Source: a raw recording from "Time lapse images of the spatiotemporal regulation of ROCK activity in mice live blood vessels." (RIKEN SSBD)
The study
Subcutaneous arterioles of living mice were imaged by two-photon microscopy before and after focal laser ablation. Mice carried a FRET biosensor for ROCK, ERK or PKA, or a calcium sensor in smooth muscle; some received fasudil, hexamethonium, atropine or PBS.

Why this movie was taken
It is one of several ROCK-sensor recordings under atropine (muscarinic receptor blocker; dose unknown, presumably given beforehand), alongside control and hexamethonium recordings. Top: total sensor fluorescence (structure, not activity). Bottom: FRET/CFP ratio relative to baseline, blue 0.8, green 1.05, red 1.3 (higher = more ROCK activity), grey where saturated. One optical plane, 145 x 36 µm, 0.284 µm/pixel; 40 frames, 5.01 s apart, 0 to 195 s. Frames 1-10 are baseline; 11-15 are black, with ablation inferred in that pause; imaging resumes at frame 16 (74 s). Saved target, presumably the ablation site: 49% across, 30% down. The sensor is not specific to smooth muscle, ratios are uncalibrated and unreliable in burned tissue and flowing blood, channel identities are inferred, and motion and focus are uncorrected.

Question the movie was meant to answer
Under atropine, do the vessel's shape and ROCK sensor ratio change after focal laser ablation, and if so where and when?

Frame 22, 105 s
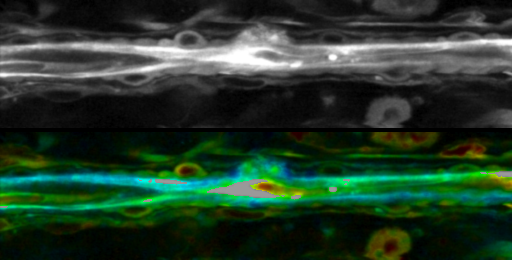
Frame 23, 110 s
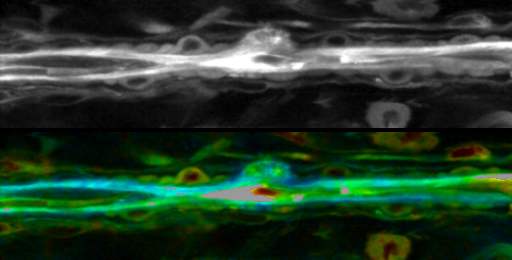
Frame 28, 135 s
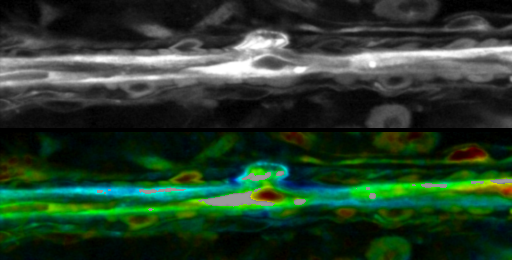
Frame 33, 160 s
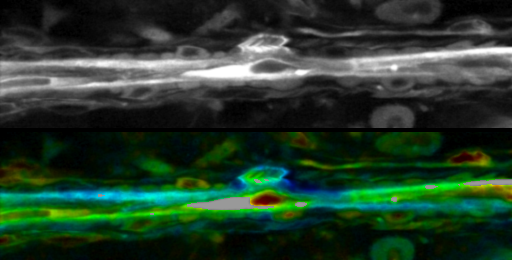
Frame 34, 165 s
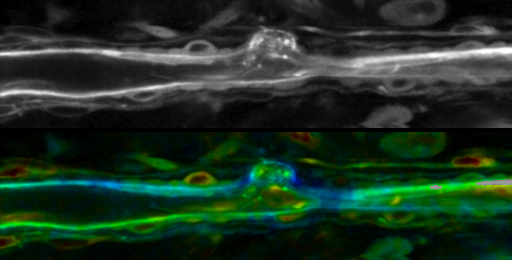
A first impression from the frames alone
A local ROCK-ratio rise far beyond the burn that the notes do not report. Seen: the last 5-10 µm of the target wall is already yellowish at baseline. After ablation it reads higher, most clearly around 130-155 s with some saturation, while the wall nearer the burn stays at a middle ratio. The summary says there is no rise beyond the burn, which may hold only for the middle stretch. Inference: muscle or endothelium at a distance may raise ROCK activity through conducted or mechanical signalling, like the late rise beyond the burn in one control recording. Overlap with the high-ratio cell, motion at the edge and saturation are strong alternatives.

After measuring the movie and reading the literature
Inner wall reads higher far from the burn
In one squeezed small artery, the inner side of the wall 55-75 µm from a laser burn briefly gave a higher ROCK-sensor reading while the outer side did not, but the reading rose and fell with camera overload, so whether the enzyme became more active there is untested.

First, what failed or could not be tested. The claim of remote ROCK activation needs raw channels, a z-stack, a wider field and a ROCK-insensitive sensor or fasudil; none was available. The reading follows wall saturation (Spearman 0.88 over 25 frames). No other opened movie shows the same isolated transient patch (0 of 5). On a coarse measure, the opposite end of this movie gains as much (0.06-0.10 against 0.07-0.08), and 11 of 40 far blocks across six movies gain at least 0.08.

What is seen is narrower than "the wall rises". In one vessel, the luminal flank of the target-side wall at the right edge read 1.07-1.10 before the burn, 1.00-1.11 just after imaging resumed, 1.12 at 90 s, 1.16-1.21 at 130-170 s, then 1.08-1.15. It increases with distance, from 1.09 at 56 µm to 1.22 at 72 µm, while 36-52 µm stays near 1.05. The outer flank is flat and the opposite wall gains about 0.05. The core is saturated.

The perivascular cell does not explain this; green layers separate it from the wall. The rise survives brightness matching and a margin around saturated pixels, and the ratio is lower beside saturation than 6-9 px away. Approximate tissue tracking leaves about +0.08, though baseline and constricted tissue match poorly.

I first thought narrowing explained the rise. A test came out against that: wall separation is unrelated to the reading (Spearman 0.13), and very squeezed frames 17-18 read only 1.01-1.04. The leading inference is now a change in the sampled plane and light: former lumen holds grey tissue, beside a bright wall, at an end that already read slightly high. Detector nonlinearity is a real rival, but its expected link with saturation differs in sign between movies (+0.75 to -0.90). A true rise in the inner layer is possible; the cell type is unidentified.

The processing could contribute. The video is one optical plane, spatially smoothed, gamma-adjusted, compressed, colour-coded and clipped at 1.3, and the patch is cut by the field edge. Smoothing alone does not fit the profile; single-plane sampling and clipping could.

One control has a larger far-side rise, but it is sustained and continuous with the burn side. It shows the measurement can detect a rise. The nearest paper opened, PMC7431600, reports conducted constriction that weakens with distance, without ROCK. The source paper was not found; the record does not mention the patch.

Judgement: a real change in the displayed ratio in one patch; cause undecided, more likely optical than biological.

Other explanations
1. True local ROCK rise in the inner wall (endothelium or inner muscle), about 27%. For: intensity-matched, survives saturation margin and approximate tracking, builds gradually. Against: outer flank flat, opposite wall nearly flat, strong link with saturation, not isolated on the coarse measure; no ROCK-insensitive sensor or fasudil match.
2. Detector saturation or nonlinearity, about 18%. For: Spearman 0.88 with saturated fraction, same sign frame to frame (r 0.59); if CFP clips, ratio is biased up, and which channel clips is unrecorded. Against: lowest beside saturated pixels (1.115 at 1-2 px), highest 6-9 px away (1.177); other saturated stretches read 0.94-1.09 nearby. Other movies disagree in sign: block correlations run from +0.75 (control 191229_3c) to -0.90 (control 200115_4b).
3. Higher-ratio tissue sliding in from outside the field, about 8%. For: yellow tissue at the extreme edge in frames 16-19, wedge at the edge by frame 29; moves of up to about 10 px. Against: r -0.26 with displacement; about +0.08 remains after tracking. Baseline-to-post matching is poor.
4. Overlap with the perivascular cell, under 3%: separated by green layers.
5. Whole-field drift, under 3%: outer flank flat. A rounded extravascular cell rose from 1.01 to 1.18 in frames 17-25, was 1.00-1.03 in frames 30-36, and rose again to 1.12 by frame 40; the timing differs. So non-vascular readings also change.

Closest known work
Nearest opened: PMC7431600 (passages read). Electrically triggered constriction in isolated perfused mouse afferent arterioles spreads along the wall and weakens with distance. Same: remote wall response to a local stimulus. Differs: diameter only, no ROCK readout, decays with distance. Left as new: only the uncertain, isolated inner-wall ROCK-ratio patch.
PMC11548655 (abstract only): single-colour ROCK FRET sensor; calcium-dependent ROCK activation in fibroblasts. Same: ROCK sensor. Differs: cultured cells.
PMC4188025 (passages read): two-photon FRET calcium imaging in mouse ear arterioles. Same: ratiometric arteriole imaging. Differs: calcium, no injury.
PMC7383902 (passages read): intravital FRET review; passages returned concern RhoA/ROCK in cancer. Differs: not vessels.

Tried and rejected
Rejected: spill from the perivascular cell; uniform drift. My own first idea, that narrowing alone drives the reading: came out against. Not supported as a sole cause: simple smoothing halo and brightness alone, lateral motion alone. Not rejected: detector nonlinearity, change of plane. Discarded as unreliable: phase-correlation drift, which disagreed with template matching. Not found: the same patch in the five other movies. Not runnable: separate raw channels, z-stack, wider field, ROCK-insensitive sensor, fasudil comparison.

